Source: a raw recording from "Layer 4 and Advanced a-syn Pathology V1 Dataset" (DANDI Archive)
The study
Alpha-synuclein preformed fibrils, which seed Lewy-like aggregates, were injected into mouse primary visual cortex (V1), and neuronal calcium was imaged there in vivo months later. The layer 4 part used Scnn1a-Cre:GCaMP8s mice, 3-6 months after injection.

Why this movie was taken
It is one of many runs collected to follow V1 activity after injection; nobody chose it for what it shows. It is a spontaneous activity run in live mouse 1780, 3 months after injection, 400 µm deep; the file does not say whether this mouse got fibrils or was a control. Two-photon imaging of GCaMP8s, mainly in layer 4 excitatory neurons; it brightens when they fire and does not label aggregates. Left: fluorescence, fixed contrast. Right: dF/F of the same field against each pixel's 30th percentile in this clip, black 0% to white +68%; fine speckle is noise, embossed edges are tissue motion. The clip is 59.6 s cut from a longer run: 150 frames, 0.4 s apart, each averaging 4 raw frames (10 Hz), so faster changes are blurred. Frames were downsized, smoothed and rigidly aligned (shifts up to 4 px); bleaching was not corrected. Scale not recorded; orientation may be rotated or mirrored.

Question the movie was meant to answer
Which cells, if any, change in brightness during this minute, when, and are the changes separate or shared across the field?

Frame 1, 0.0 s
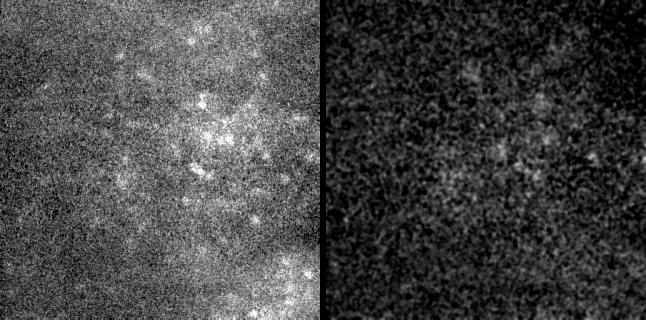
These are excitatory neurons of layer 4 in mouse V1, the main cortical target of visual thalamus, embedded in a neuropil of their own dendrites and axons and thalamic and local inputs. When such a cell fires, calcium enters through voltage-gated channels and binds GCaMP8s, whose fluorescence rises quickly and falls back as calcium is pumped out. With no stimulus being presented, activity should come from recurrent circuitry, ongoing thalamic drive and shifts in arousal, and layer 4 cells can fire alone or be recruited together. The run asks which pattern this patch shows three months after injection; aggregates are unlabelled and the treatment is unknown, so nothing here can be assigned to pathology.

At the start the network looks mostly quiet. Compact bright spots, probably somata and some processes, concentrate in the middle of the field and in one corner, but that brightness mixes indicator expression and resting calcium with firing. The dF/F is more telling: a few central cells and the diffuse neuropil around them sit modestly above their own low baseline, as does a spot near the edge, while most tissue stays within noise. That could be weak local activity or the tail of an earlier event; one frame cannot separate these.

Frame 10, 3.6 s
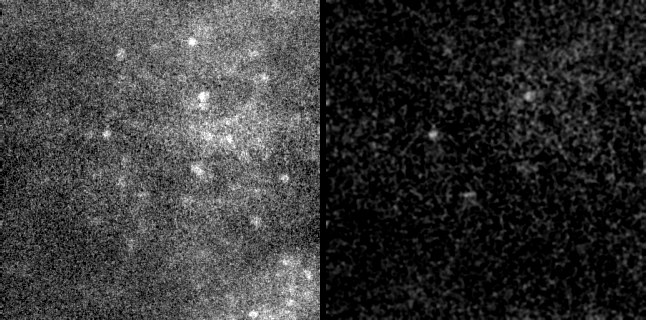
The patch stays loosely active for the first seconds, then quiets, and two separate cells stand out instead. The diffuse signal dips by 1.2 s but returns to its starting level at 2.0-2.4 s before falling to its lowest so far at 3.6 s, and one central cell stays weakly raised to nearly 3 s. That return does not fit one earlier event simply decaying; fluctuating neuropil drive with a few weak cell responses fits better.

At 3.2 s one cell in the upper centre and another well to its side rise together above baseline, both by roughly a fifth over their surroundings, and both are slightly stronger at 3.6 s while most neighbours stay within noise. The side cell was barely visible before, so it probably fired a brief burst, as sparsely active layer 4 cells can. The two rise within the same 0.4 s sample, which could mean common input or coincidence; one pairing cannot decide. Both stay high as the diffuse signal drops, so surrounding neuropil is not their source. A small elongated spot below them appears only at 3.6 s and is not yet a secure event.

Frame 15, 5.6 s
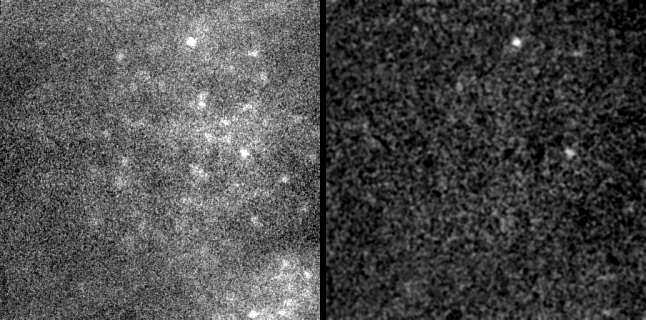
Activity passes from one pair of cells to other individual cells, rather than spreading across the patch. The two cells active at 3.6 s fall to about half by 4.0 s and to a trace by 4.4 s, a decline that fits calcium clearance after a brief burst. The elongated spot below them vanishes at once, so it should not be counted as an event.

A third cell, beside the central cluster, rises abruptly at 4.0 s, holds a steady level from 4.4 to 5.2 s and climbs further at 5.6 s. Holding and then climbing suggests repeated firing, since a single GCaMP8s transient should be falling by then. At 5.6 s a fourth cell, toward the field's upper edge, jumps within one sampling interval. It was already bright without much dF/F, so its earlier brightness was mostly steady indicator signal. The diffuse dF/F also climbs between 4.4 and 5.6 s, to its highest level so far, so a shared neuropil input may accompany these cells. It rises more gradually than the fourth cell and far less, so it cannot account for that cell's jump.

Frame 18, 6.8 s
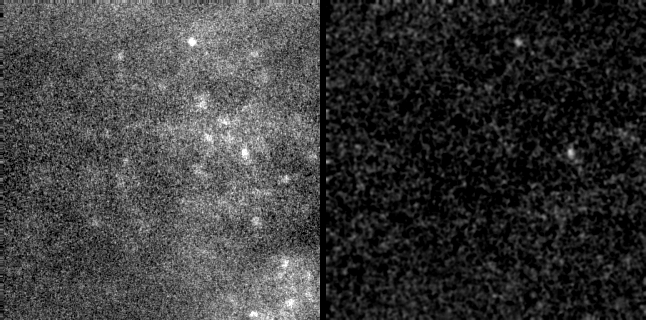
The two active cells follow separate courses, and no other cell clearly joins them. The fourth cell, toward the field's edge, is strongest at 5.6 s, loses about a third of its signal by 6.0 s and then declines slowly, with about half still present at 6.8 s. The first drop fits calcium clearance, but the slow remainder suggests that a few further spikes followed the burst. The third cell, beside the central cluster, climbs further to peak at 6.0 s and is still raised at 6.8 s. Its elevation has now lasted nearly 3 s, which strengthens the case for repeated firing rather than one decaying transient. Their signals overlap but peak at different times, so shared input need not be invoked.

The diffuse dF/F falls across much of the field, most clearly at 6.8 s. Neuropil activity may be subsiding, perhaps as common synaptic drive weakens. However, cells across the patch lose about a fifth of their usual prominence at that moment and the third cell looks stretched, so tissue movement or a small focal change could explain part or all of the drop.

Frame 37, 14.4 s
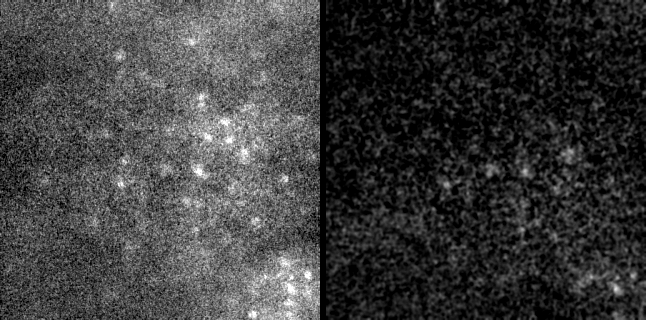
One cell in the bright corner produces the strongest event so far. It rises at 8.4 s, reaches the top of the dF/F range by about 9 s, stays there to about 11 s and halves by 12.0 s, but a weaker signal persists at 14.4 s. Such a plateau and tail suggest sustained or repeated firing followed by slow clearance or occasional late spikes. Its nearest neighbours stay flat, but it is not quite alone: between 8 and 10.4 s a corner cell at the field's border, one near the side edge and one in the central cluster also rise weakly.

The diffuse dF/F is raised from 8.0 to 10.8 s and has collapsed by 12.0 s, which could be shared neuropil drive, for example during a brief arousal. Cells across the patch blur momentarily at 7.6 s and again at 11.2-12.0 s, so the tissue probably moved then, and the final collapse may be partly mechanical. The third cell disappears by 9.6 s and returns at 11.6 s, while most cells are still blurred. Its disappearance could be firing stopping or focus changing; its return is harder to blame on refocusing.

At 13.2 s several cells step up within one sample, in the upper centre, at the cluster's lower edge and farther to the side, and corner cells join by 13.6-14.4 s. Focus had largely recovered by 12.8 s, so loose co-activation is plausible, though it involves only a handful of cells.

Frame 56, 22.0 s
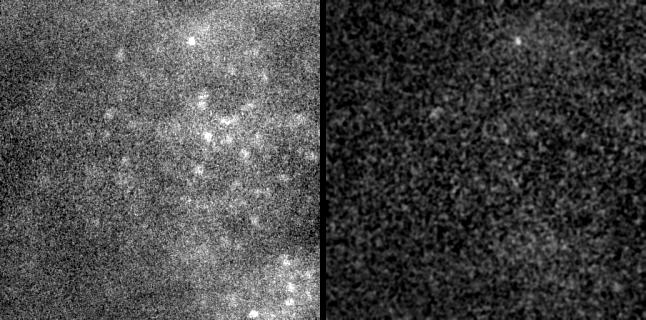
The third cell, beside the central cluster, becomes the clearest responder again. Active since 11.6 s, it peaks at 14.8 and 16.8 s, is still at more than half strength at 18.4 s and reaches baseline only by about 20.8 s. An active episode of roughly 8-9 s, with repeated peaks, points to renewed spiking rather than one burst and decay. Other cells overlap it: a second corner cell, next to the one that fired at 9-11 s, peaks at 16.4 s and fades by about 20 s, and the upper-centre cell flares at 17.2 s. Their peaks fall at different times, so the co-activation stays loose.

Activity then appears elsewhere. A cell well to the side rises abruptly at 20.8 s, peaks at 21.2 s and is fading at 22.0 s. The fourth cell, toward the field's upper edge, fires again at 21.6 s and is still raised at 22.0 s. Each probably fired a brief burst.

Diffuse dF/F is high near 17-18 s, lowest at 20.8 s and high again at 21.2-22.0 s, out of step with the cells. The cells keep their usual visibility through this swing, so fluctuating neuropil drive is likelier than movement. The side cell rises just when the diffuse signal is lowest, so neuropil contamination cannot explain it.

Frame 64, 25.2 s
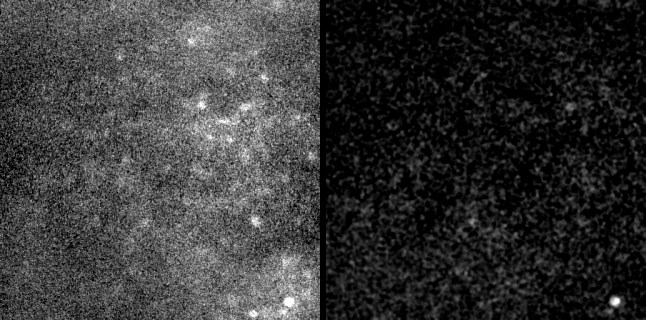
A single cell in the bright corner builds up to a strong event, after a lull in which only weak signals remain elsewhere. The fourth cell and the side cell lose most of their dF/F by 23.2 s, as expected from calcium clearance. The fourth cell stays visibly bright afterward, so most of its brightness is steady indicator signal.

The corner cell is already slightly raised from 23.2 s, climbs through 24.0-24.4 s and is strongest at 25.2 s, while its neighbours stay flat. A stepwise rise over about 2 s suggests accelerating or repeated spiking rather than one abrupt burst. It is not the corner cell that fired at 9-11 s but a neighbour, so this group contributes different cells at different times.

Diffuse dF/F lifts at 24.4-24.8 s and collapses by 25.2 s, exactly when the corner cell peaks, so the two are separable. The cells keep their usual visibility as it falls, which favours changing neuropil activity over tissue movement. A cell between centre and corner is weakly raised at 23.2-24.0 s; slight firing is possible but not secure.

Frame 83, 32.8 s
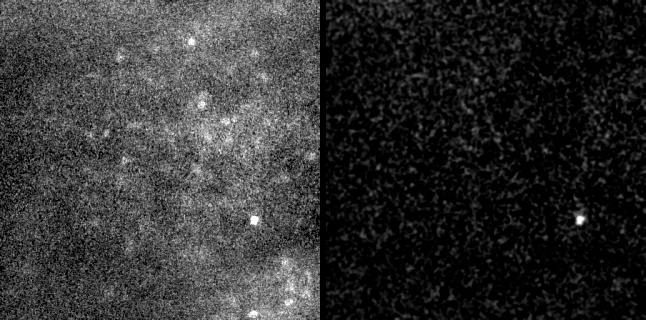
Firing passes between scattered single cells again, in a sequence rather than as a shared event. The corner cell holds high to about 26.8 s and then declines unevenly, still weakly raised at 28.8 s. Its whole episode lasts some 6 s, so late spikes probably prolong it. The upper-centre cell rises briefly at 26.0 s. An upper cell toward the edge starts at 26.8 s, peaks at 27.6 s, stays strong to 28.8 s and is weak by 30.4 s, so it probably fired a burst of its own.

The upper-centre cell rises again at 28.8 s, together with diffuse signal around it, so local neuropil may contribute. The side cell that fired at 21 s is raised from 29.6 to 30.8 s, strongest at 30.0-30.4 s, a second probable burst. The fourth cell, toward the upper edge, fires again at 30.8 s, while the border corner cell shows a weaker rise from 28.8 to 31.6 s. Several of these cells have now responded more than once.

The cell between centre and corner, slightly raised since about 29 s, jumps at 32.4 s and reaches the top of the range at 32.8 s. Diffuse dF/F is low and its neighbours are flat, which argues against a field-wide rise and favours a private burst.

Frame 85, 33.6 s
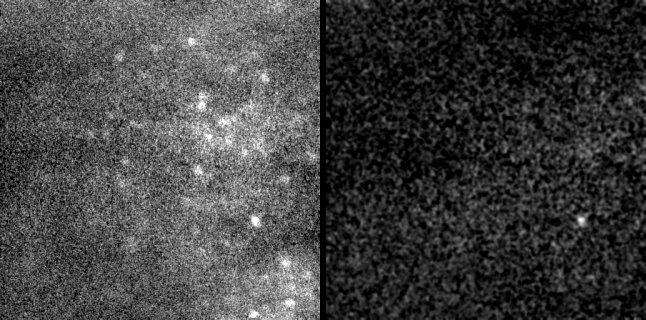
The cell between centre and corner is now recovering from its burst, probably clearing calcium as its firing stops or slows. Its dF/F steps down from the top of the range at 32.8 s, through 33.2 s, to about two-thirds of its peak above the surroundings at 33.6 s, still compact. GCaMP8s is a fast-rising but comparatively slowly decaying member of its family (PMC10060165), yet a fall this gradual over 0.8 s leaves room for a few late spikes.

Diffuse dF/F moves the other way, lifting by 33.2 s and again by 33.6 s, somewhat more around and beside the central cluster. Because the cell falls as its surroundings rise, neuropil contamination cannot account for its transient, which strengthens the case for private firing.

The central and corner cells show no distinct dF/F, and their visibility does not change over these frames. The diffuse lift is therefore better explained by a shared rise in neuropil activity, in dendrites and axons around silent cell bodies, than by tissue moving, although nothing here identifies its source.

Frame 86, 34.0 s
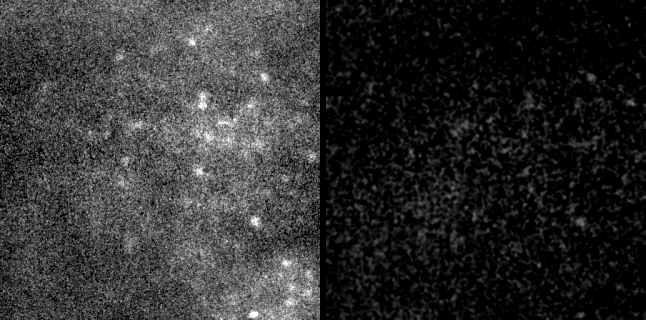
The cell between centre and corner loses more than half of its remaining transient in one step. Its compact dF/F at 33.6 s shrinks to a weak patch above noise, so its firing has probably slowed or stopped and most of the extra calcium has been cleared, though a low signal remains. It stays among the brighter cells in the raw fluorescence, as expected if much of that brightness is steady indicator signal.

Diffuse dF/F also collapses across most of the field within the same 0.4 s. Part of the cell's apparent step is therefore its surroundings dimming, so it should not be read as a clean decay rate; but the cell falls even relative to the tissue beside it. The other cells keep their usual visibility as the diffuse signal drops, so a focal shift is a poor explanation, and a quick end to shared neuropil activity is likelier. An upper cell toward the edge shows a weak rise, not enough to count. This burst still looks private.

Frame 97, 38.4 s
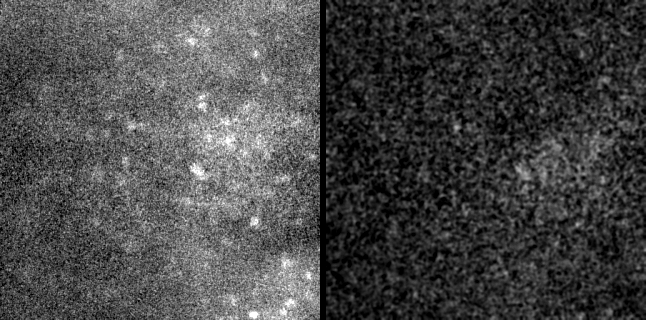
No new strong single-cell burst appears here; the main change is in the diffuse signal, which swings across the whole patch. It is almost absent at 34.8 s, returns by 35.6 s, is lowest of all at 37.2 s and recovers within 0.4 s, then peaks at 38.4 s, strongest beside the central cluster. Swings of up to 15% between neighbouring samples need a fast common cause. The cell bodies change much less than the background and keep their usual visibility, which argues against both refocusing and flickering illumination and favours shared activity in dendrites and axons. In other mouse V1 recordings neuropil signals are coherent over at least 200 µm (PMC5519560).

A cell at the cluster's lower edge is modestly raised at 38.0-38.4 s while the neuropil around it is also high, so its own firing is not secure. The cell between centre and corner rises again at 35.6 s, stays weakly raised to about 38 s and is lost by 38.4 s, probably through a few late spikes. A side cell and the upper cell toward the edge are also weakly raised for one to two seconds, possibly through occasional spikes.

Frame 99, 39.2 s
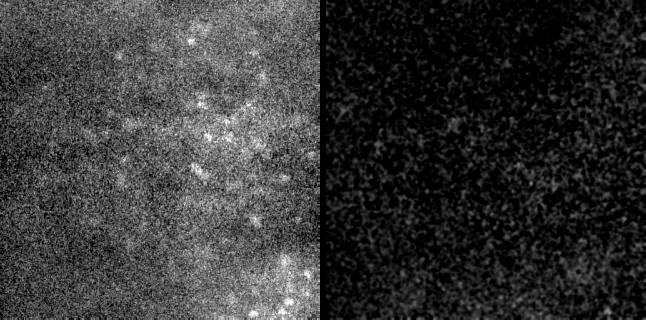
The diffuse rise at 38.4 s does not last, and the patch returns to near silence without any cell taking over. The signal falls in two steps. By 38.8 s it has dropped most in the upper part of the field while a weak patch lingers beside the central cluster and in the lower part, and by 39.2 s that too is almost gone, with only a faint haze left toward the corner group. Calcium clearance after a brief shared drive to the neuropil could produce this, with local inputs ending at different times. Cells are only slightly less visible by 39.2 s, too small a change to account for the whole fall, though some movement cannot be excluded.

The cell at the cluster's lower edge fades gradually from its weak peak at 38.0 s to near noise at 39.2 s. It stays bright and elongated in raw fluorescence, so most of its brightness is steady indicator signal, and its modest rise should not be counted as a secure burst. A spot among the corner cells shows only at 38.8 s, too briefly to establish firing.

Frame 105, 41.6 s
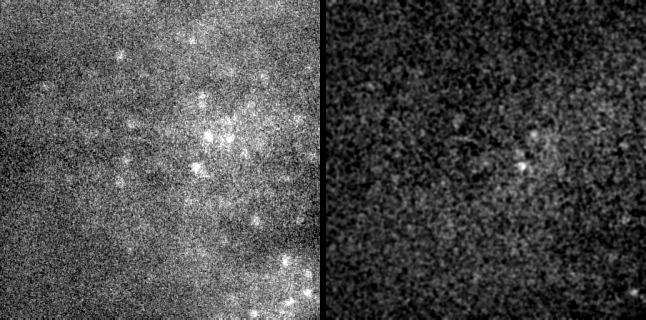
The patch falls almost completely silent and then two cells in and beside the central cluster become active, one about a second after the other. At 39.6 and 40.0 s dF/F is near zero nearly everywhere while the somata stay visible, so reduced neuropil drive is a better explanation than blur.

A central cell rises at 40.4 s, along with diffuse signal, but is clearest at 40.8 s when that signal has collapsed. Neuropil contamination therefore cannot explain its rise, and a brief burst is likely. It weakens at 41.2 s and is still raised at 41.6 s, perhaps through further spikes.

The cell at the cluster's lower edge begins to rise at 41.2 s and jumps by 41.6 s to become the strongest. Diffuse signal lifts across the field in the same sample, but this cell rises far above its own surroundings, so firing is probable. The staggered onsets could reflect local recruitment or coincidence. A corner cell is raised only at 41.6 s, and a cell near the field's edge is weakly raised from about 40.4 s; both are too uncertain to judge yet.

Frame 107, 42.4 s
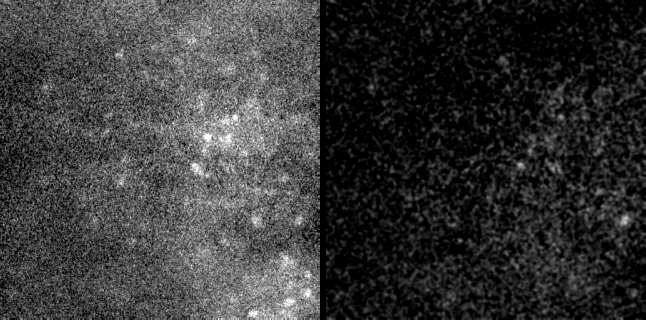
The cell at the cluster's lower edge is now recovering, probably clearing calcium after a brief burst. Its dF/F halves between 41.6 and 42.0 s, then holds at about that level and is still compact at 42.4 s. The first drop fits clearance; the pause suggests a few late spikes. The central cell that rose first has lost its distinct signal by 42.0 s, so the two overlapped only briefly. The corner cell raised at 41.6 s loses most of its signal in one step and should not be counted as a secure event.

Another cell, near the field's edge between the central cluster and the corner group, jumps between 42.0 and 42.4 s while diffuse dF/F is falling. Neuropil contamination is therefore an unlikely cause, and firing is probable, though a single sample cannot show its course.

The diffuse signal falls unevenly, first in the upper part of the field and lingering beside the cluster and toward the corner. Shared neuropil drive could be ending last there. The cells' overall visibility is nearly unchanged, although a few look dimmer than usual, so a small tilt or depth shift may add to the pattern.

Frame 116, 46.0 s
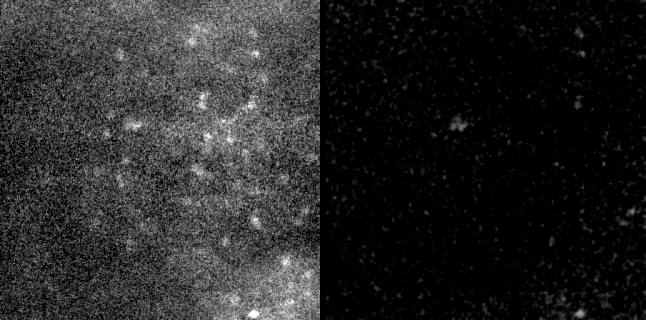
Two structures far apart become active in overlapping episodes, while the patch-wide signal rises and falls around them. First, the cell near the edge peaks at 42.8 s, outlasts the diffuse dF/F into a nearly dark field at 43.2 s and is lost by 43.6 s. That strengthens the case for a brief burst followed by calcium clearance; a weaker signal returns there from 44.0 to 45.6 s.

A corner cell at the field's border then rises from a trace at 43.6 s to a peak at 45.2 s and is still raised at 46.0 s, which suggests repeated firing. An elongated structure to the side of the central cluster, perhaps one cell with a process or two close cells, is faint at 44.8 s, clear by 45.6 s and persists at 46.0 s. Both remain after diffuse dF/F collapses, so neuropil contamination cannot explain them.

The diffuse lift at 44.0 s is field-wide and brief; by 45.6 s the last of it lies around the corner. The cells keep nearly their usual visibility through these swings, so shared synaptic drive to the neuropil is likelier than a depth shift.

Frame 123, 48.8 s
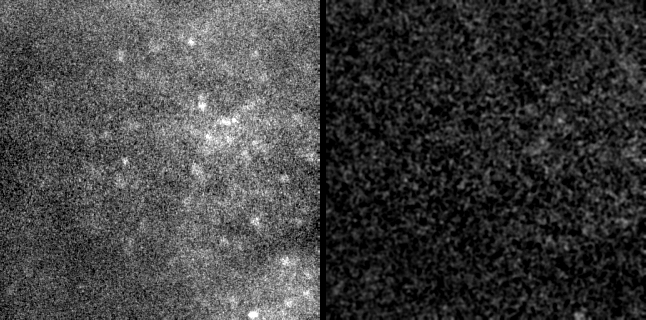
The activity moves from two persistent sources to a diffuse rise across the patch. The elongated side structure stays raised to about 47.6 s, dipping at 46.8 s, and fades into the rising background by 48.0-48.4 s. The corner cell at the border remains raised, at about half to two-thirds of its peak, to 48.8 s, some 5 s after its first trace. Both stay visible as diffuse dF/F swings up at 46.4 s and down at 46.8 s, so neuropil contamination is not their source. Repeated spikes with incomplete calcium clearance are the probable cause of the corner cell's long plateau.

An upper cell begins to rise at 47.6 s, is compact at 48.0 s and fades over the next two samples. That course fits a small burst and clearance, though it is weak.

The diffuse signal is raised by 48.0 s, dips slightly at 48.4 s and is broad again at 48.8 s, with a weak concentration in the central cluster. The cells stay as visible as usual while the haze grows, so shared synaptic drive to the neuropil is likelier than a depth shift.

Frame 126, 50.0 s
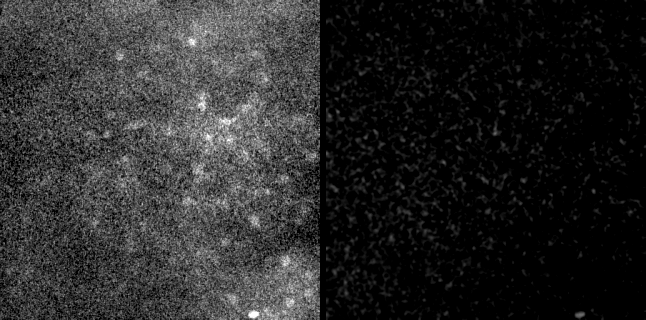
The diffuse signal drains out of the patch, leaving the corner cell at the border as the only clearly active cell. That cell's dF/F is stronger at 49.2 s than at 48.8 s and stays compact to 50.0 s, when the tissue around it is nearly black. It has now been raised for about 6 s through opposite swings of the background, with fresh peaks along the way, so continued spiking with incomplete calcium clearance is probable. A lasting focal offset would have to affect this cell far more than its corner neighbours, which do not follow it.

The diffuse fall is uneven: by 49.2 s the signal survives weakly between the central cluster and the field's edge, at 49.6 s toward the corner, and by 50.0 s only as a faint haze on the opposite side. Local neuropil inputs could end at different times. The cells keep their usual visibility throughout, so a depth shift is a weaker explanation, although a slight tilt cannot be excluded. The weak concentration in the central cluster is gone by 49.6 s, and no cell there fires convincingly.

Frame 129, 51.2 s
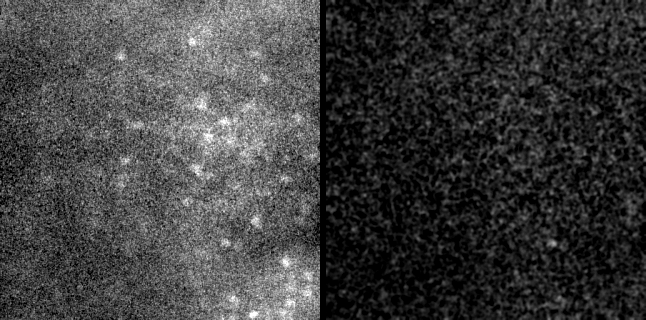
The corner cell at the border finally ends its long active episode. Its dF/F is still compact at 50.4 s, somewhat clearer than at 50.0 s, then weakens by 50.8 s and is lost in noise by 51.2 s. The decline is seen against its own surroundings, so it is not simply the rising background hiding the cell; calcium clearance once spiking stops or slows is probable. A corner neighbour rises from a trace at 50.4 s to a weak signal at 50.8 s and is weaker by 51.2 s, so its firing is unproven.

The elongated side structure that was active at 45.6-47.6 s brightens again at 50.4 s, when diffuse dF/F is lowest, and has halved by 50.8 s. Neuropil contamination cannot explain that, and a second brief burst is likely. An upper central cell flickers in the same sample, too weakly to count.

The diffuse signal then lifts across the patch by 51.2 s, more likely through shared neuropil drive than movement because the cells stay as visible as before. A small cell between the cluster and the corner group also rises in that sample, too late to judge.

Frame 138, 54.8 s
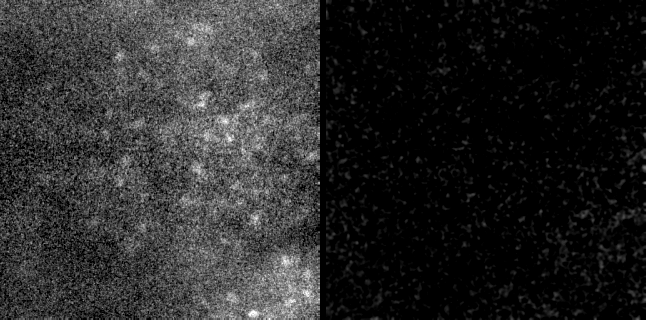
The patch goes through another brief field-wide rise and then falls almost silent, with only one short single-cell response standing out. Diffuse dF/F climbs to a broad peak at 52.4 s, drops sharply by 52.8 s and is nearly gone by 54.8 s. Shared synaptic drive to the neuropil, followed by calcium clearance, could produce this. The fall is uneven: the signal lingers among the upper cells through 53.6 s, yet the last faint haze at 54.8 s lies toward the corner group. Cells are only slightly less visible than usual here, so a tilt or depth shift is possible but not needed. The whole field has also dimmed slowly over the run, probably through bleaching or drift, which deepens this late silence.

The upper cell that rose at 48.0 s stands above this background again, first at 51.6 s and most clearly at 52.4 s, and is fading by 52.8 s. A repeat at the same place supports brief firing by that cell. The small cell between the cluster and the corner group weakens by 51.6-52.0 s while the diffuse signal is high. Neuropil contamination therefore does not explain it, but its firing remains unproven. A corner spot appears only at 52.8 s, too briefly to count.

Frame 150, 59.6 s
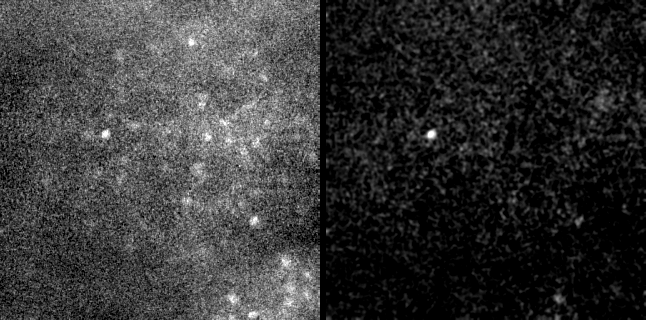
The patch ends with a single side cell, well away from the central cluster, firing strongly. Its dF/F is within noise at 58.8 s, a trace at 59.2 s and at the top of the range at 59.6 s. It is the same cell that fired more weakly at 3.2-3.6 s, faint for most of the time between. No adjacent cell rises with it, so a private burst is very likely, though the clip ends before any clearance can be seen.

Before that, the neuropil is almost silent through 56.4 s, but cells are not: a corner cell, weakly active near 51 s, rises clearly at 56.0 s and fades over the next second, and the upper-centre cell also responds at 56.0 s. Diffuse signal then lifts at 56.8-58.0 s, and a cell just below the central cluster rises above it, peaks at 58.0 s and fades by 58.8 s, still visible after the diffuse signal collapses at 58.4 s; a brief burst is probable. The diffuse signal returns partly by the end, mainly away from the corner. Cells are somewhat less prominent in these last seconds, so focus drift may contribute to the weaker changes.

Over the minute the somatic events are mostly separate and staggered, and several cells fire more than once; only the diffuse signal is broadly shared.

